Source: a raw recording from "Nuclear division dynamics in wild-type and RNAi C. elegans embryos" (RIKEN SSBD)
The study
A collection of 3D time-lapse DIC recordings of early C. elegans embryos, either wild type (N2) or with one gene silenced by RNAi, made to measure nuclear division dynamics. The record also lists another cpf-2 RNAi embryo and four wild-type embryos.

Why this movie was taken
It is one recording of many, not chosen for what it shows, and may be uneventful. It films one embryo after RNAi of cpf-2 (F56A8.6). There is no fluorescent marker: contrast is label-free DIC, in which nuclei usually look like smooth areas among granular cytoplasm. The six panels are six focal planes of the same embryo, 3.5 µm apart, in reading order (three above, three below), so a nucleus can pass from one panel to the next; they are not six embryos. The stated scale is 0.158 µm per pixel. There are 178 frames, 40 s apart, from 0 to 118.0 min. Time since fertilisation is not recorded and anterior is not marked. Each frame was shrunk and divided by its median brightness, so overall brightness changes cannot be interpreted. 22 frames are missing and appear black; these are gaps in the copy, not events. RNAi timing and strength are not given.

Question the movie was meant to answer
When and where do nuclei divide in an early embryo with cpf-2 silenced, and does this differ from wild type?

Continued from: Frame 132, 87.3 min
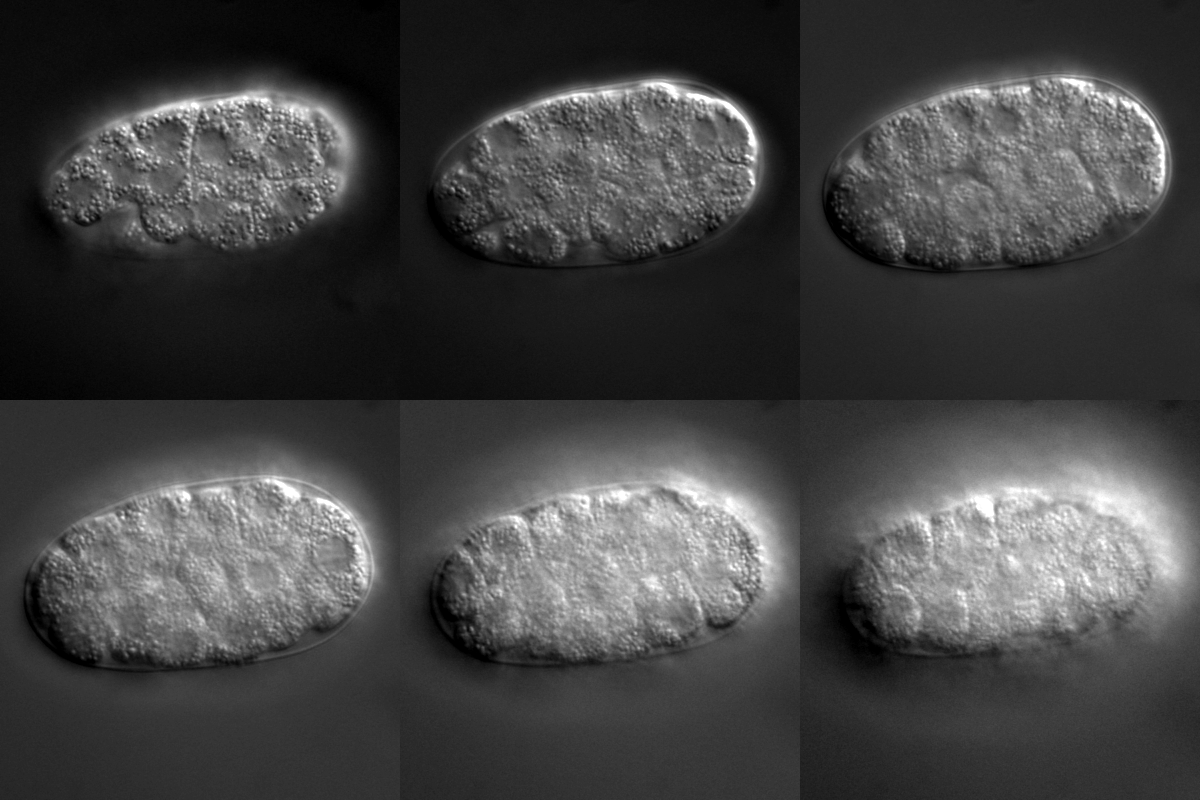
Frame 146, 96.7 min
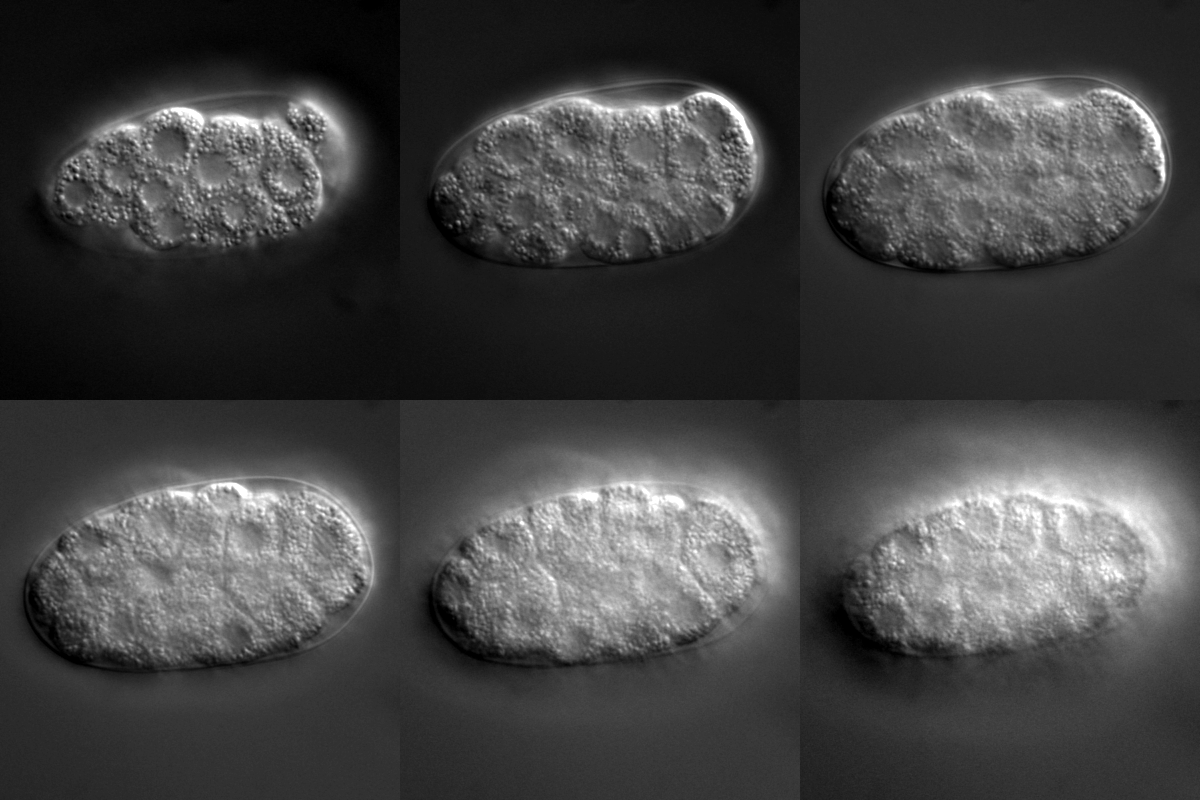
The AB descendants have finished cleaving and returned to interphase, rebuilding their nuclei in smaller cells, while the ventral-posterior surface begins to sink. Small, soft clearings became rounder between 87.3 and 92.0 min, and by 96.7 min the shallow planes hold many outlined nuclei, so the round is complete. No further synchronous division is apparent.

The ventral-posterior surface draws inward, slowly until 93.3 min and more obviously by 96.7 min, and a rounded posterior cell, or part of one, projects past the resulting hollow. Two neighbouring nuclei that probably descend from Ea and Ep lie under its floor, about 3-4 µm farther from the ventral surface than at 89 min. In wild type, Ea and Ep internalise on the ventral side from the 26-cell stage, by apical contraction while neighbours extend over them (PMC3583717). This sinking could be that process starting late, after an extra division, but repacking or rolling could also produce it, and no membrane marker shows which.

The anterior-dorsal notch is closing as cells spread. A nucleus near the posterior tip, probably D or P4, stays outlined. No cpf-2 arrest appears.

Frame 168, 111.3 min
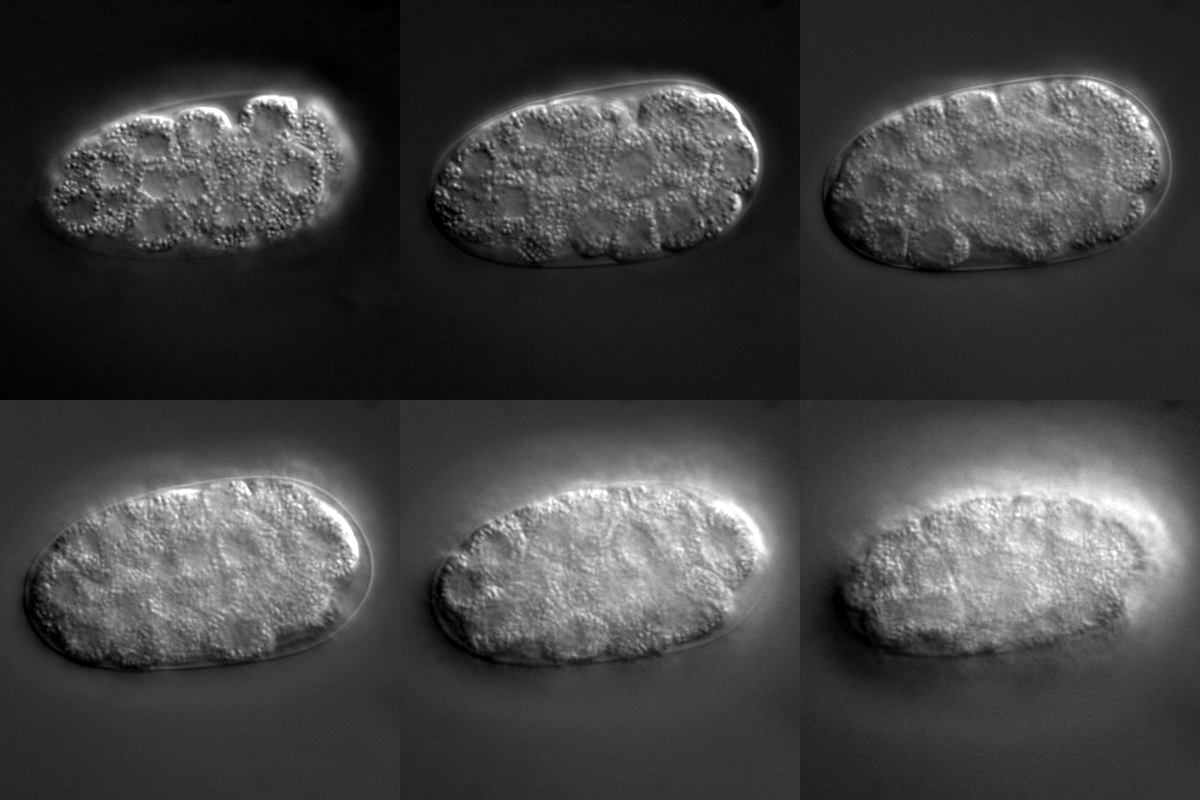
The surface cells are closing the ventral-posterior hollow, while division has become patchy. The hollow deepened until about 101 min. A rounded cell bulged in from its anterior side by 104.0 min, and nucleus-bearing cells then narrowed the hollow from both sides to a small notch by 111.3 min. The paired nuclei beneath its floor, probably E descendants, now lie below these neighbours. In wild type, neighbouring cells extend over internalising cells and meet in a rosette on the ventral side (PMC3583717). The place and sequence here fit gastrulation, though cell identity rests on following nuclei without a marker. A new gap in the deeper planes at the dorsal-posterior surface suggests that rolling or general repacking also contributes.

One shallow central cell probably divided: its clearing stretched by 104.0 min, and paired smaller clearings lie nearby by 106-111 min. The large posterior shallow nucleus stayed outlined throughout. Most shallow nuclei are intact about 25 min after the last AB round, so another has not visibly begun. This fits continued cycle lengthening; without matched controls at this stage, I cannot attribute it to cpf-2 RNAi.

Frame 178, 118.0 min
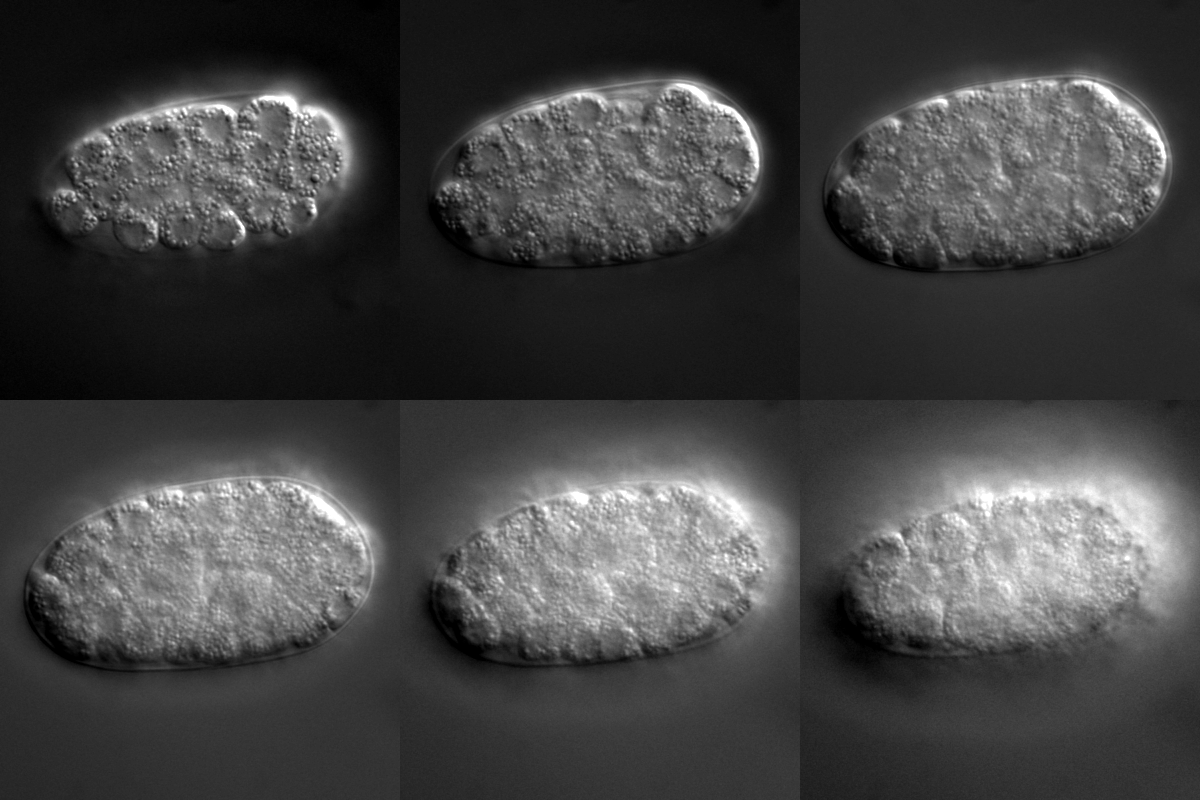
Many AB descendants are entering or completing another division round, about 30 min after the last, compared with 20-22 min before it. Along the dorsal edge, two cells rounded up by 114.0-114.7 min, their clearings began to divide at 115.3 min, and small daughters with new borders bulge there by 116.7-118.0 min. Shallow central nuclei, outlined at 111.3 min, became soft, merging clearings by 114.7-116.7 min, consistent with envelope breakdown and spindles excluding yolk. Rounded, bordered cells have also appeared in the deepest anterior plane, though mitotic rounding or rolling could bring some of these into view. A large posterior-ventral nucleus stays outlined, so division remains asynchronous.

The dorsal-posterior gap narrowed to a cleft between two rounded cells by 112.7-113.3 min, then largely closed by 114.7 min, probably as adhesion flattened them together. The ventral notch persists, so closure over the cells beneath it is incomplete.

The recording ends with division continuing: cpf-2 RNAi has not visibly arrested this embryo, perhaps because of maternal product or partial knockdown. Any effect would lie in timing or position, such as the early division of the probable E daughters.

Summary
An early *C. elegans* embryo divides its cytoplasm without growing, on timers that differ between lineages, while cortical tension and adhesion pack the cells inside the eggshell. This zygote began with apposed pronuclei (0 min) and cleaved by 6.7 min into a larger AB and smaller P1. AB cleaved by 18.7 min and P1 by 20.0 min, giving the four-cell diamond. ABa and ABp divided together at about 31 min, EMS from about 34.7 min and P2 from about 37 min, leaving MS and E ventrally, C dorsally and P3 at the posterior tip. The next order was also normal: AB (46-48 min), MS and E (about 52 min), C (57 min), P3 (62-65 min). The embryo rolled partly about its long axis from 38 min and back from about 53 min. Further AB rounds came at 62-65, 84-87 and probably 114-118 min, so intervals lengthened from roughly 14 to 30 min. The probable E daughters divided at about 82 min, still at the ventral surface. A hollow then formed there and neighbours partly closed it.

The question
The movie answers this partly. Up to the 24-cell stage the order, axes and size asymmetries look wild-type. From the AB cleavage to that of its daughters took 14.0 min, against 13.3-14.0 min in four wild-type embryos and 12.7 min in the other *cpf-2* RNAi embryo, measured the same way with 0.7 min between frames. Division was not arrested by 118 min. The one candidate difference is in the E lineage: its daughters cleaved about 30 min after birth, when the MS daughters took about 21 min. Published wild-type cycles are 40-42 and 22-24 min (PMC4152275). I could not identify the same cells in the wild-type recordings, knockdown was not measured and this is one embryo, so the difference is unproven.

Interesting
1. The probable E daughters entered mitosis before the neighbouring AB round, and one rounded up at the surface. The long E cycle depends on high expression of *wee-1.1* in E, but *wee-1.1* mutants still gastrulate (PMC4152275). Faulty 3′ processing of new embryonic mRNA could shorten the cycle. My confidence in the cells' identity is moderate and in the cause low. Lineaging histone-labelled embryos with an endoderm reporter, with and without *cpf-2* RNAi, would test it.

2. The ventral-posterior hollow formed from about 93 min, the nuclei beneath it sank 3-4 µm, and neighbours narrowed it by 111 min, yet a notch persisted. In wild type, endoderm internalises on the ventral side from the 26-cell stage (PMC3583717). This may be late or incomplete gastrulation, or simple repacking; my confidence is low to moderate. A membrane marker and longer filming would decide.

3. Ventral nuclei sank and dorsal ones rose between about 38 and 50 min, then reversed by about 62 min, suggesting the whole embryo rocked. Chiral cortical flow during AB divisions or compression by the mount could drive it; I am moderately confident of the motion, not its cause. Comparing uncompressed embryos would help.

